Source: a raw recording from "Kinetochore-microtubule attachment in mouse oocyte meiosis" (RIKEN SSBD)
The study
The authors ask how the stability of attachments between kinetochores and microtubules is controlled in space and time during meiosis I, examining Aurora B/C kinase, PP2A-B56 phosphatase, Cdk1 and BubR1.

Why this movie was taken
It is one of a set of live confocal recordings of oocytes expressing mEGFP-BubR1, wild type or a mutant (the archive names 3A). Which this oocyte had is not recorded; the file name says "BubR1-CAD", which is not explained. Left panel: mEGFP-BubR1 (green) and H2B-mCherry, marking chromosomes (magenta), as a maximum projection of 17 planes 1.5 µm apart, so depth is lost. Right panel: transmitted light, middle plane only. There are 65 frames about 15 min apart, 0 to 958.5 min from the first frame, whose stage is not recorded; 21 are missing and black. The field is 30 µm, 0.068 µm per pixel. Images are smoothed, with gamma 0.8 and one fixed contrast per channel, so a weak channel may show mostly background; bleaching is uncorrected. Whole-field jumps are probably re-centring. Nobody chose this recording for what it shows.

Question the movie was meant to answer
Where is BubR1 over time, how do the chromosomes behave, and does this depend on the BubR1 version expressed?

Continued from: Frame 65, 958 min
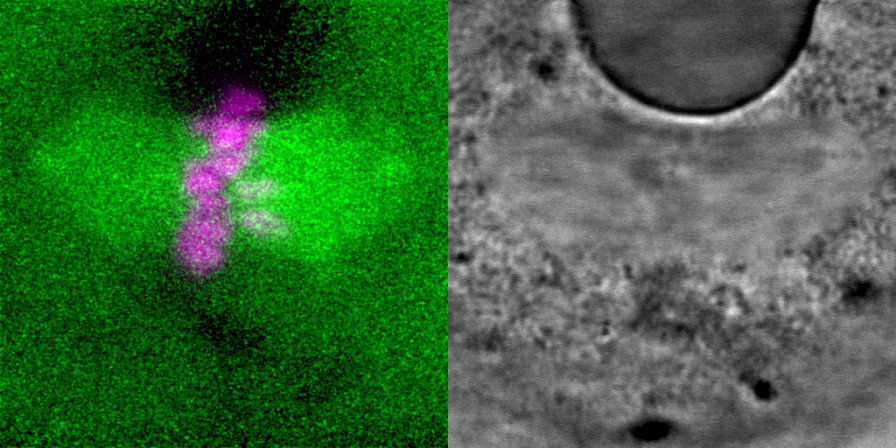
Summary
This mouse oocyte completed meiosis I and reached a metaphase II-like state. Germinal vesicle breakdown, by 30 min, gave BubR1 access to the chromosomes, and kinetochore foci appeared from 45 min. By 105-120 min the bivalents had spread around a BubR1-rich cloud with kinetochores facing inward, probably on an unlabelled microtubule ball. Homologous kinetochores were pulled apart, and by 210-225 min a bipolar arrangement had formed, so spindle forces could draw bivalents toward an equator. Congression stayed reversible and left only a loose band at 344 min. Bivalents had resolved into smaller bodies by 359 min, and two groups had separated by 374 min, as expected when cohesin cleavage releases homologues. The retained chromosomes compacted by 389 min, then began separating by 464 min and were widely spread by 524 min, with no nucleus seen to re-form. A new spindle gathered them into a band by 539 min and, while turning by about 40°, into a denser plate by 659 min. Alignment kept fluctuating to 958 min, without anaphase II.

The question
Partly. BubR1 was mainly cytoplasmic and low in the nucleus at 0 min, then diffuse among the chromosomes at 30 min. Its foci marked probable kinetochores from 45 min, were brightest at 150-165 min, and dimmed by about a third by 329-344 min while the diffuse cloud did not fade. Most were then lost abruptly by 359 min, around anaphase onset. A few weak points at 464 min suggest brief reloading on entry into meiosis II; afterwards BubR1 was diffuse, brightest over the spindle region, and distinct kinetochore foci could not be established. Chromosomes spread, congressed incompletely, segregated (359-374 min) and realigned (524-958 min). Segregation accuracy was not measurable. Dependence on BubR1 version is not answered: three companion oocytes show the same order of loading, dimming and loss at anaphase, but the version is unrecorded in all of them. Attachment stability and PP2A-B56 were not visible.

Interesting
1. Anaphase I began about 5-6 h after envelope breakdown from a loose band, and two or three chromosomes trailed at 374 min. Three companion oocytes of unrecorded version took roughly 6 to 8.5 h, so this one was the earliest of four. Checkpoint signalling may have been satisfied or weak despite offset bivalents; in mouse oocytes it tolerates a few misaligned ones (PMC3898714). The sequence is fairly certain, the cause is not. Compare anaphase timing, Mad2 and cold-stable microtubules with uninjected, wild-type and 3A oocytes.

2. BubR1 probably returns to kinetochores only briefly and weakly in meiosis II: a few points at 464 min, hard to find by 524 min. Companion oocytes reload clearly as chromosomes separate and then dim again, and human oocytes also recruit BUBR1 in prometaphase II (PMC5347135). The peak here may fall in the missing frames at 479-509 min. Confidence is moderate for reloading in the set, low for its strength in this oocyte. Stain fixed oocytes for BubR1 and a centromere marker, adding nocodazole to test reloading.

3. Two slim bodies lay off the meiosis II plate at 958 min after repeated loosening toward both poles. Their H2B-mCherry is not unusually weak, so poorly held sister pairs are as plausible as prematurely separated chromatids. Companion oocytes also show bodies off the meiosis II plate, so this need not be peculiar to this oocyte. Chromosome spreads with centromere staining, or faster imaging of labelled centromeres, would distinguish these.

